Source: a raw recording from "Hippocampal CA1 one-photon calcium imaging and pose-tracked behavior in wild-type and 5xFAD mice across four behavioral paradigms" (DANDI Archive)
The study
The collection was made to ask how CA1 cells represent place, movement, objects and context across days, genotypes and treatments. In this paradigm, wild-type and 5xFAD (amyloid model of Alzheimer's disease) mice explored a round 98 cm arena for 12 min on three days, with saline or the NMDA-receptor blocker MK-801 given before day 2.

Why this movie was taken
It is one recording of many, not chosen for what it shows. A freely moving 12-month-old male 5xFAD mouse received MK-801 (0.3 mg/kg i.p.) about 11 min before the clip, which starts 511 s into the session. Dorsal CA1 is imaged by one-photon miniscope through a GRIN lens; GCaMP6s brightens as calcium rises in active neurons. Left: fluorescence, fixed contrast. Right: local rise above each pixel's baseline, diffuse background removed, black 0 to white +46.1%; field-wide changes show only on the left. 178 frames, 0 to 59.43 s, about 0.33 s apart, each averaging 10 camera frames, so fast events are blurred. Pixels 2.48 µm. Motion-corrected by the authors; lossy compression leaves blocky texture. Video scoring gives speed, arena zone and rearing (53.6-54.8 s).

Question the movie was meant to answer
Which CA1 cells change in calcium during exploration under MK-801, when, and is there any relation to movement, position or rearing?

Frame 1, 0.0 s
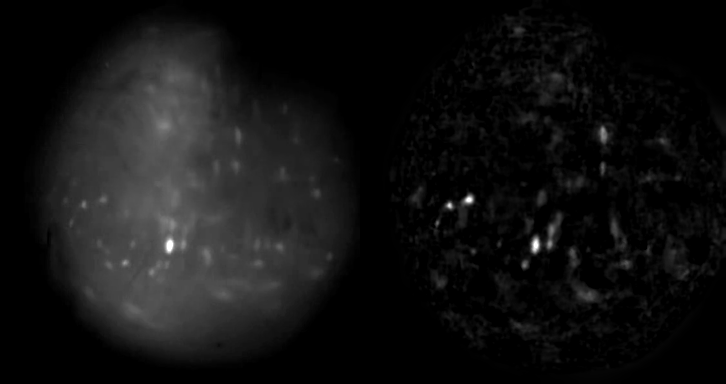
Dorsal CA1 is a sheet of pyramidal neurons whose excitatory input comes mainly from CA3 and entorhinal cortex, while local interneurons limit how many fire together. In exploring mice, many of these neurons fire in bursts at particular places. Each burst opens voltage-gated calcium channels, and GCaMP6s reports the calcium as a quick rise and a slower decay over a second or more. MK-801 blocks open NMDA-receptor channels, removing a route for dendritic calcium and burst-promoting current while sparing AMPA-driven spiking. NMDA block can also weaken interneuron drive, so its net effect on CA1 firing is not obvious. Amyloid in this 5xFAD mouse may disturb excitability further, and without a control the clip cannot separate the two.

At this moment activity is sparse but not silenced. One neuron carries strongly raised calcium, with weaker signals in close neighbours; a separate pair is bright near the field's edge, and two elongated sources are moderately active. Other spots in raw fluorescence barely exceed their own baseline, so they are probably neurons with high resting signal or indicator expression rather than active ones. Broad, faint patches may be out-of-focus cells or dendrites. A single frame cannot tell whether the bright cells are rising or decaying, or link them to behaviour.

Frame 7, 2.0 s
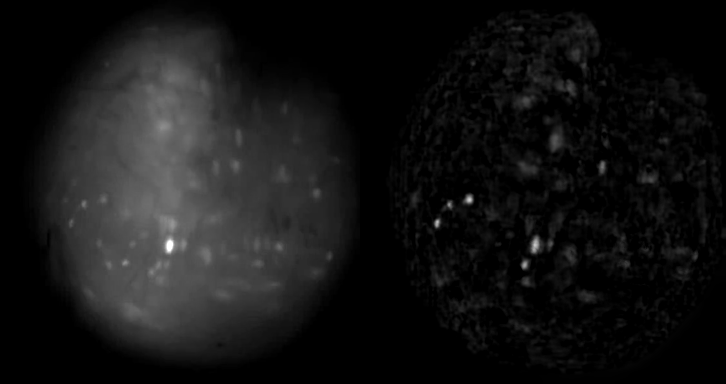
CA1 activity is turning over cell by cell rather than rising or falling together. The upper of the two elongated sources loses its calcium signal within about 1.3 s, while the lower one stays moderately active, so they probably belong to different neurons. The upper cell had probably stopped firing before or near the clip's start, leaving pumps and exchangers to clear calcium and GCaMP6s to release it. The strongest neuron loses about half its signal by 1.7 s and is already rising again at 2.0 s. The elongated signal beside it keeps falling through that rebound, to about a quarter, so it is not simply scattered light.

Meanwhile, a small cell just below the strongest neuron brightens within the first second, and a neuron near the field's edge switches on abruptly at about 1.3 s beside the already active pair, which stays raised but is itself declining. Broader, dimmer patches appear in sequence elsewhere, probably from out-of-focus cells or dendrites. New calcium rises therefore still occur under MK-801, consistent with spiking driven by AMPA receptors, though residual NMDA current cannot be excluded.

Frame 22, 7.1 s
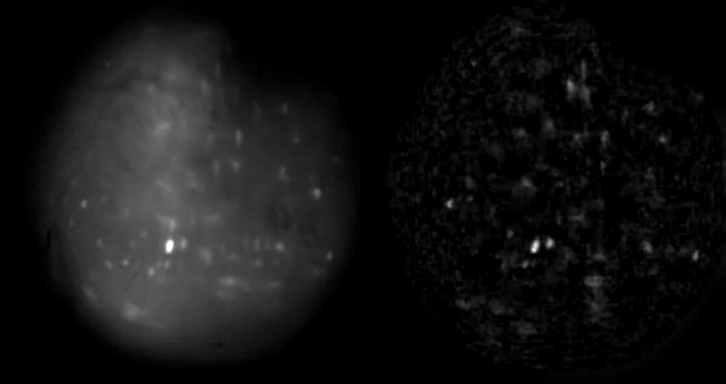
One CA1 neuron fires anew and a close neighbour joins it, while the group near the field's edge falls quiet. The strongest cell regains calcium sharply at about 2.4 s, stays high to about 6 s, then weakens. One burst would decay over those seconds, so this plateau probably reflects repeated spiking that replenishes calcium as fast as it is cleared. It starts as the mouse enters the centre zone (1.9 s) at the fastest pace of these seconds, near 19 cm/s, and weakens once the mouse is slower and by the wall, which would fit tuning to place or speed but is a single pass. The neighbour jumps only at 3.7 s and is still raised at 7.1 s; this lag argues for a second neuron rather than scattered light. Shared input or overlapping place fields could explain their overlap, as could chance.

The edge trio separates too: two members lose most of their signal by about 4.7 s, the third recovers briefly at 4 s and fades only by 6.7 s, and the middle member brightens again by 7.1 s. The remaining elongated source fades slowly, and another cell at the opposite edge appears from 6 s. Sustained firing evidently remains possible under MK-801.

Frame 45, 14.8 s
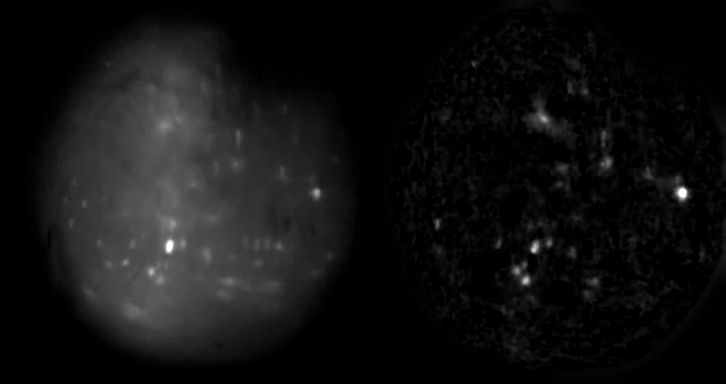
CA1 passes through a quieter spell, then several separate neurons raise calcium almost together. The strongest cell fades over about 3.5 s after 7.1 s, as expected if its firing stopped or slowed, while its neighbour declines more gently. Another neuron switches on at about 7.7 s together with a thin process running up from it; both fade by about 12 s, the process first. Their joint onset suggests one of the cell's own dendrites, whose thin calibre lets calcium clear faster. From about 10 to 13 s a few sources carry moderate signals and most are quiet.

Between 13.8 and 14.8 s a neuron near the field's edge, on the far side from the early trio, goes from near baseline to the brightest in view, probably after a burst. It was already visible in raw fluorescence, which supports the idea that some such spots are resting neurons. The strongest cell recovers at 13.8 s, and its small neighbouring cluster brightens, one member by 13.1 s and others by 14.4–14.8 s. A distant, diffuse patch also rises, probably out-of-focus cells or dendrites. The mouse had just left the wall for the middle zone (13.1 s), so a change of place or view could drive this overlap, as could shared internal input or chance; most cells do not join.

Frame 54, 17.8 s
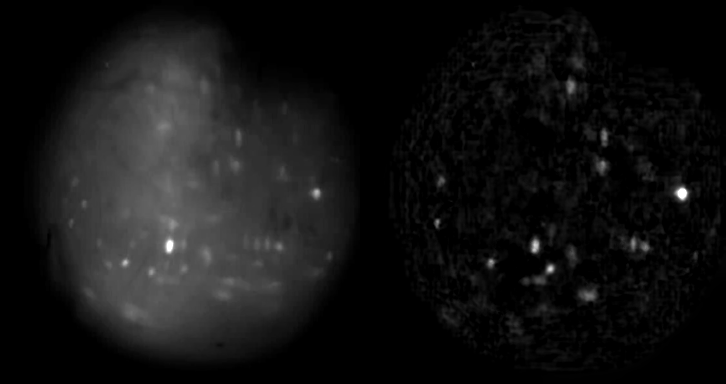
CA1 activity passes from one small set of neurons to another while the neuron near the field's edge stays strongly raised. Its signal remains near the top of the displayed range for about 3 s, with little dimming in raw fluorescence, so repeated spiking is more likely than one burst, although slow GCaMP6s decay contributes. The small cluster that rose at 14.8 s fades by 16.1 s and is largely gone by 16.8 s, as does the distant diffuse patch, consistent with calcium clearance after firing stops.

By 16.8 s a different neuron close to that cluster and another farther aside brighten, along with a broader, probably out-of-focus source. By 17.5 s the strongest cell has recovered after a dip, and two adjacent sources elsewhere switch on together. Such staggered recruitment would fit changing position or behaviour, but also internally generated activity. Neighbouring cells taking turns argues against a shared local calcium wave.

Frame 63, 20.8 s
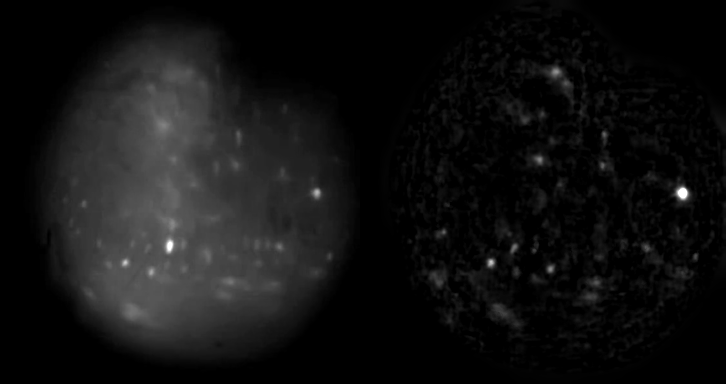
The active CA1 set turns over again, while the neuron near the field's edge stays raised. Its signal has now lasted about 6 s and its raw fluorescence, which is not clipped, holds a nearly flat level about twice that before the rise. This strengthens the case for continued spiking over a single decaying burst, although a nearly saturated indicator or the averaging of frames could smooth out individual bursts.

The neuron brightest in raw fluorescence declines gradually to near its baseline by 20.8 s, yet still looks brightest, so much of its raw brightness is resting signal or indicator expression. A neuron in the small cluster below it fades more slowly. Of the two adjacent sources that switched on together, one is nearly lost by 19.5–20 s while the other lingers weakly, suggesting separate cells.

A central source appears by 20.1 s, and a dimming neuron near the strongest raw source rebrightens steeply by 20.8 s, probably after renewed firing. The mouse slows to about 1 cm/s from 20 s, so this new firing begins as it comes to rest. Broad patches also emerge, perhaps from out-of-focus cells or dendrites.

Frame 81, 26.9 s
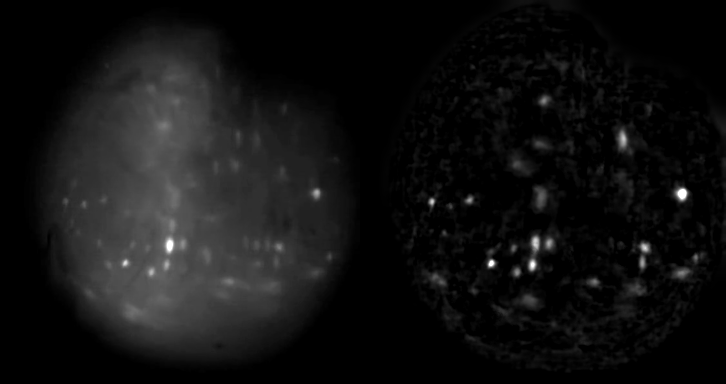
CA1 recruits new neurons in staggered groups while the mouse is almost still, then several become active nearly together. A few small cells along one side of the field gain calcium from 22.8 to 24.2 s, and some remain raised at 26.9 s. Across the field, a row of neighbours brightens over the same period, but its members fade at different times and another cell just below rises by 25.5 s. That staggering argues against one shared source. The mouse moves at only about 1 cm/s throughout, so these cells are not simply being switched by travel through place fields; head turns, shifts of arousal or internally generated activity are likelier drives.

Between 25.9 and 26.9 s the neuron brightest in raw fluorescence rebounds with an adjacent companion and the nearest cell below, while an elongated source farther away also switches on. Shared input could recruit them, as could coincidence. The edge neuron has now stayed high for about 12 s, implying continued spiking, and the neuron that rebrightened at 20.8 s has stayed high too, so prolonged activity is not unique to one cell.

At 24.8 s a thin streak briefly crosses this second persistent neuron. A small cell at the streak's lower end switches on at the same moment, so one of its dendrites is a likely source.

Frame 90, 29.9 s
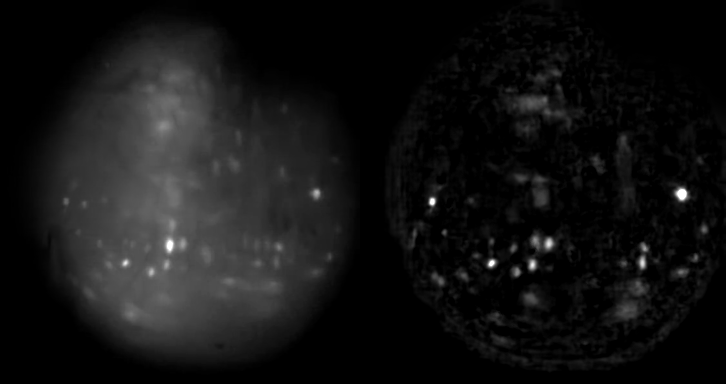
Neighbouring CA1 neurons hand activity over while the long-active edge neuron keeps its calcium high, now for about 15 s. The elongated source stays bright until about 28.2 s, then falls to under a third by 29.9 s, as expected if firing stopped and calcium was cleared. In the stacked pair across the field, the upper cell weakens after 28.9 s while the lower one strengthens by 29.5 s; a third source beside them rises and falls around 27.2–28.5 s. On the opposite side, one small cell brightens as its neighbour fades. These opposite changes support separate neurons with partly different inputs rather than a shared optical signal. The mouse is still nearly motionless, so the handovers do not need a change of place.

The neuron brightest in raw fluorescence falls to near its baseline by 28.5 s while its companion stays raised. It then refires briefly at 29.2 s, just before the companion and the cell below strengthen again at 29.5–29.9 s. Their decays therefore differ, but their renewed rises within a second hint at partly shared input. Faint arches and streaks near the fading elongated source could be dendrites or vessels.

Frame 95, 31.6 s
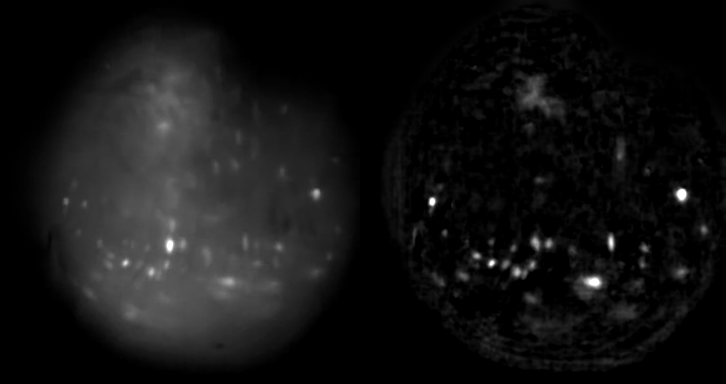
CA1 recruits two more sources as several recently active neurons lose calcium. A broad source low in the field emerges by 30.6 s and strengthens to among the brightest by 31.2–31.6 s, also brightening in raw fluorescence. A slender source above it starts at about the same time but climbs more gradually, peaking so far at 31.6 s. Rises lasting about a second suggest several spikes adding calcium rather than one brief event. The broad source's halo could mean an out-of-focus cell or close neighbours firing together. Shared input might explain the matched onset, though coincidence remains possible.

The lower cell of the stacked pair meanwhile fades steadily, as expected if its firing slowed or stopped. The companion of the neuron brightest in raw fluorescence also declines, while that neuron recovers modestly; in the nearby cluster, another small cell brightens by 30.9 s. The edge neuron remains high, now for about 17 s, so continued firing is still likely despite this turnover.

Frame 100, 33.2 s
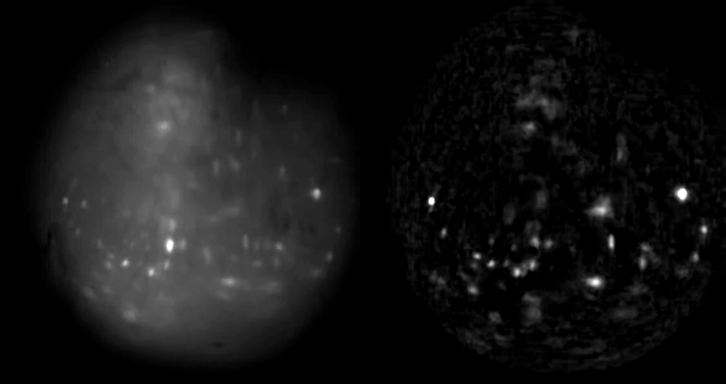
CA1 recruits another broad source while the two that rose at 31.6 s pass their peaks. The new source, above the slender one, is barely detectable at 32.6 s but clear by 32.9 s and brighter still at 33.2 s, with a faint elongated counterpart in raw fluorescence. Its irregular outline could come from an out-of-focus cell, overlapping neurons or a calcium-filled dendrite.

The low source loses its halo by 32.6 s while its core stays bright, so the halo may have been a separate deeper cell or neuropil, though clipping of the core could hide a matching decline. The slender source holds until about 32.6 s, then dims, consistent with slower firing and calcium clearance.

A small cell below the edge neuron also brightens by 31.9–32.2 s, another below it is visible by 33.2 s, and a cell toward the opposite lower edge switches on at 32.6 s. The edge neuron stays high, now for over 18 s, so these neighbours probably have their own timing. The mouse moves at only about 2 cm/s within one zone, so no locomotor event explains this recruitment.

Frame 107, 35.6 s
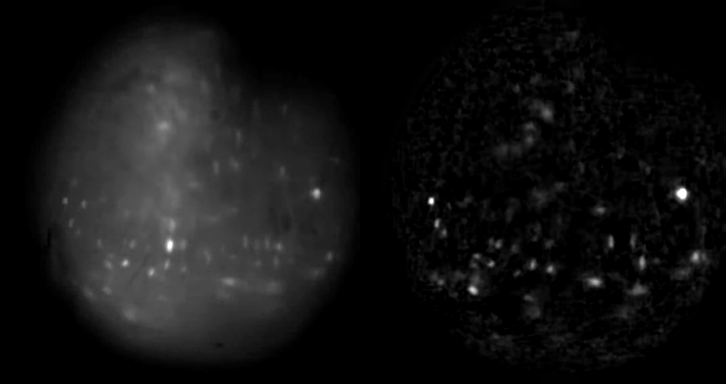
CA1 activity moves to other neurons as the two broad sources and the slender one lose calcium. The newest broad source is still strong at 33.6 s, then its irregular flank halves by 33.9 s while its core loses only about 15%; the core falls to about a third of its peak by 35.6 s. The flank dims quickly for a GCaMP6s cell body, so it may be a dendrite, which clears calcium faster than a soma, or another source; the mouse is almost still, so a movement-driven focus change is a weaker explanation. The low and slender sources decline over about 2 s, as expected if firing slowed.

The lower cell of the stacked pair recovers by 33.9–34.2 s, and a slim neighbour joins by 34.9–35.3 s. In the small cluster, one bright member fades as a cell beside it emerges. Below the long-active edge neuron, the first small cell fades while the next strengthens by 35.6 s. These handovers favour separate inputs over one shared signal. The edge neuron stays high, now for about 21 s, so its firing probably continues despite NMDA-receptor block.

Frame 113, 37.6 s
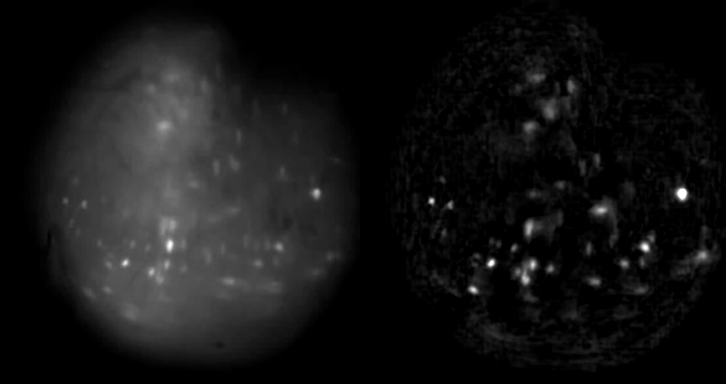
CA1 recruits a dispersed group of neurons within about a second. By 36.6 s a cell just above the fading lower member of the stacked pair brightens as its slim neighbour weakens. Another cell, to the side of the neuron brightest in raw fluorescence, is strong again by 36.9 s. Cells below that neuron rise over 36.9–37.3 s, and an elongated source directly above it gains calcium more gradually to 37.6 s, yet that brightest neuron itself stays silent. The mouse is only beginning to creep, at about 3 cm/s after a long still spell, so shared internal input or the start of movement could explain the overlap. Sources elsewhere fade, so the population is not rising as one.

The broad source that had faded to about a third by 35.6 s rebounds abruptly at 37.3 s, and its irregular flank returns with it, which makes a dendrite of the same neuron, or a regular partner, more plausible. A thin tail running down beside it is different: it leads to a row neuron that switches on in the same frame, and the same thin line appeared with that neuron's onset at 7.7 s, so it is probably that cell's dendrite. Diffuse sources far from these cells strengthen from about 36.3 s, probably out of focus. The edge neuron stays high, now for about 23 s.

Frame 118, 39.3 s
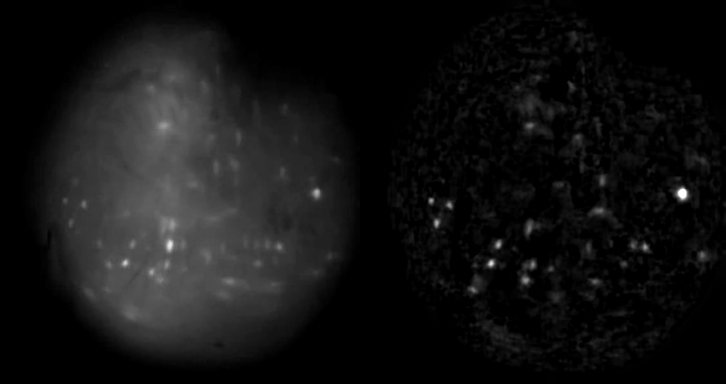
The dispersed CA1 group recruited by 37.6 s loses calcium over the next 1 to 2 s while three other small cells switch on. The elongated source above the neuron brightest in raw fluorescence, its cluster below and the distant diffuse sources all dim, consistent with slowing firing and calcium clearance. The broad source repeats its earlier order more slowly: the flank is down to about half by 38.3 s and nearly gone by 38.9 s, while the core fades later. This strengthens the pairing, but fine vessels also sharpen in raw fluorescence, so a small focus shift could help remove diffuse signals.

By 38.9 s, new rises appear in one cell beside the fading member of the row below the edge neuron, one near the bright cell beside the raw-brightest neuron, and one at the opposite edge, which strengthens to 39.3 s. A small source above the broad one appears from 38.6 s, perhaps a dendrite or another cell. The mouse returned to the wall at 37.8 s and is now walking at about 5 cm/s, so the turnover accompanies a change of place. The edge neuron stays high for about 25 s despite that change, so its activity is not confined to the middle zone where it began.

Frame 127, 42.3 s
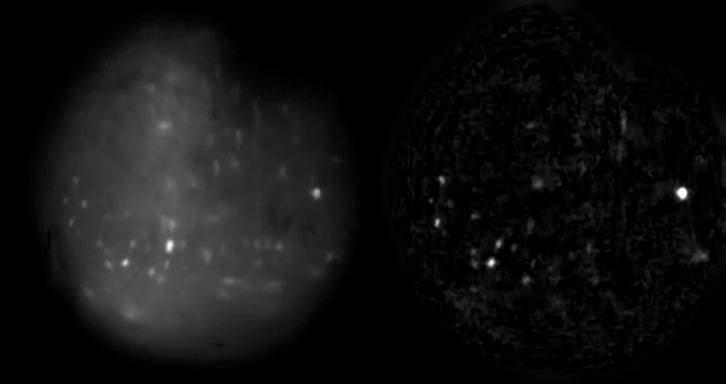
CA1 enters a quieter spell as the mouse makes a run along the wall at about 12 cm/s (40–42 s). The number of raised sources falls from about 18 during the still period to about 8, and calcium is low in many of the recently recruited neurons by 41.0 s. The elongated source above the raw-brightest neuron and the cluster below it decline gradually to 42.3 s, consistent with slower firing and calcium clearance. In the row below the edge neuron, one cell brightens at 39.6 s, then both active members are largely gone by 41.0–41.3 s. The diffuse background in raw fluorescence also dims by almost a fifth after 40.6 s, perhaps because neuropil and out-of-focus cells are less active, but a focus or blood-volume change could contribute.

Individual neurons escape this decline. The raw-brightest neuron, which had sunk to its lowest level, partly recovers at 40.3–41.0 s in raw fluorescence. The bright cell beside it weakens to 41.3 s, then rebounds by 42.3 s, probably after new spikes, with a smaller recovery in its neighbour. At the opposite edge, two cells fade while another emerges from 41.0 s. The edge neuron remains high for about 28 s, through the run, so neither stillness nor one stopping place can account for it.

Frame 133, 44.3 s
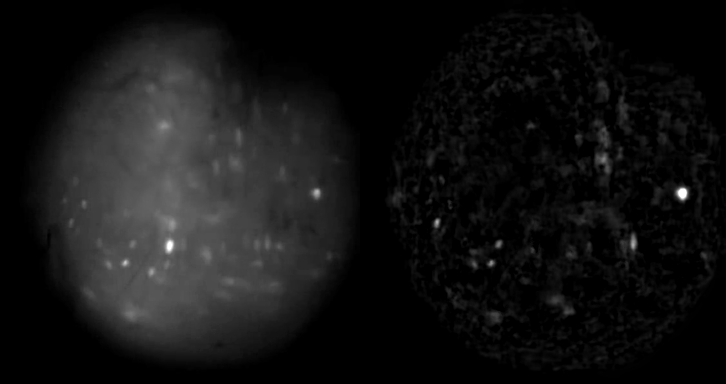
CA1 stays sparsely active, with fewer raised sources than at almost any other time, but firing shifts to a few other cells. The bright cell beside the raw-brightest neuron loses its rebound steadily to 44.3 s. Its neighbour falls more slowly and is already turning up at 44.3 s; different timing again supports separate spiking. A broad source low in the field rises by 43.3 s and fades into a diffuse patch by 44.3 s, brief enough for a short burst in a slightly out-of-focus cell.

In the row of closely spaced neurons across the field, one slender member switches on at 43.6 s and stays strong to 44.3 s without its neighbours joining equally. At the opposite edge, the upper cell fades while the lower one dips and then recovers, probably with renewed firing. Elongated patches emerge higher up by 44.3 s as the raw background, lowest at about 43 s, brightens by about a fifth; dendrites or deeper cells could contribute, but so could tissue or focus shift.

The mouse has slowed to 2–3 cm/s, yet the population does not return to its earlier level, so stillness alone does not set how many cells are active. The edge neuron remains high at about 30 s, so sustained firing is still likely.

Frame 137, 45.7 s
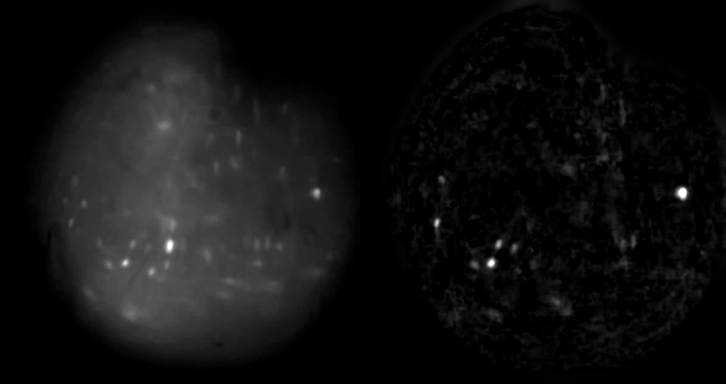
CA1 shifts activity between individual neurons while the diffuse signal around them falls. The bright cell beside the raw-brightest neuron reverses its decline at about 45.0 s and stays strongly raised to 45.7 s, most likely after new spikes. Its neighbour keeps a steadier signal, and a small cell to the other side of that neighbour emerges by 45.7 s. The slender neuron in the row across the field loses most of its calcium by 45.3 s, so its rise was a short episode of firing. At the opposite edge, the lower cell stays active and the upper one weakly returns from 45.0 s.

The elongated patches fade over about 1 s as raw background dims broadly. Reduced neuropil and deeper-cell activity could explain both, but their rise and fall with the background keeps focus or blood-volume change plausible. The edge neuron remains high at about 31 s, and is therefore not simply following this background.

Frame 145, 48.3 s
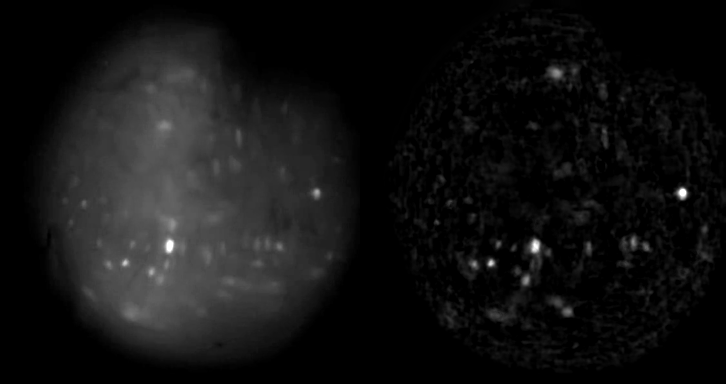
CA1 recruits new neurons in two steps as the opposite-edge pair falls silent. Three close neighbours in the row across the field gain calcium by 46.0–46.7 s and stay moderately raised, though their relative brightness shifts, so they probably share some input but spike separately. The opposite-edge cells lose most of their signal by about 47.3 s, and the bright cell beside the raw-brightest neuron weakens gradually.

Between 47.3 and 48.0 s the raw-brightest neuron rebounds abruptly, probably after a burst, and a cell some way below it strengthens by 48.0–48.3 s. This is not the nearer cell that joined it at 26.9 s; it is the cluster cell that rose alongside it at 14.4 s and rose without it at 37.3 s, so the two share timing only sometimes. The faint streak between them could be a dendrite or scattered light. A slim source toward the row builds from about 47 s, and a distant broad patch appears by 48.0 s, probably out of focus.

The edge neuron is still strongly raised at about 34 s, but its raw fluorescence has begun to slip since about 46.5 s and is almost a tenth below its plateau by 48.3 s, so its firing has probably started to slow. The mouse moves at only about 3 cm/s by the wall.

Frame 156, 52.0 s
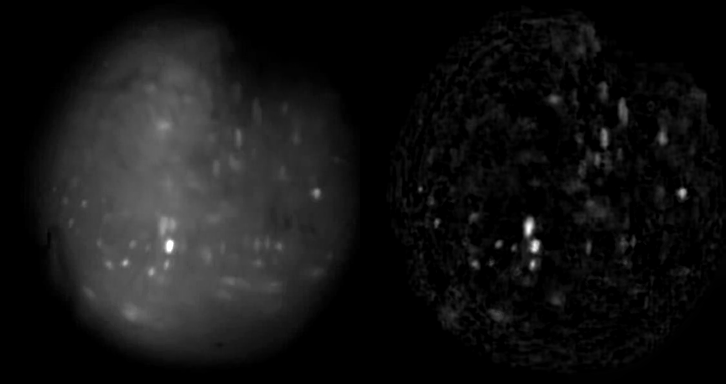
The long-active edge neuron keeps losing calcium in a slow decline that began about 32 s after its rise. The top of the displayed range hid the start, but its raw excess is about a third lower at 50.7 s than on its plateau and about half gone by 52.0 s, measured against the level just before its rise. A decline spread over many seconds is slower than GCaMP6s decay alone, so its firing probably tapers rather than stops. It is still raised at 52.0 s.

Meanwhile, the raw-brightest neuron dips by 50.0 s and recovers by 50.7 s, probably with fresh spikes. The farther cell below it fades and the nearer one switches on from 49.7 s, the same partner that rose with it at 26.9 s, so partners in this group alternate and return. The elongated source above follows from 50.4 s and climbs to 52.0 s, suggesting repeated spiking.

Higher up, slender sources, perhaps dendrites or cells seen side-on, appear in sequence from 49.0 s and persist. Staggered onsets favour activity, and the edge neuron dims without broadening, so a focus shift is an unlikely cause of its fall. The mouse is speeding up toward a 12 cm/s run; all these changes precede the scored rearing at 53.6 s, so they are not responses to it.

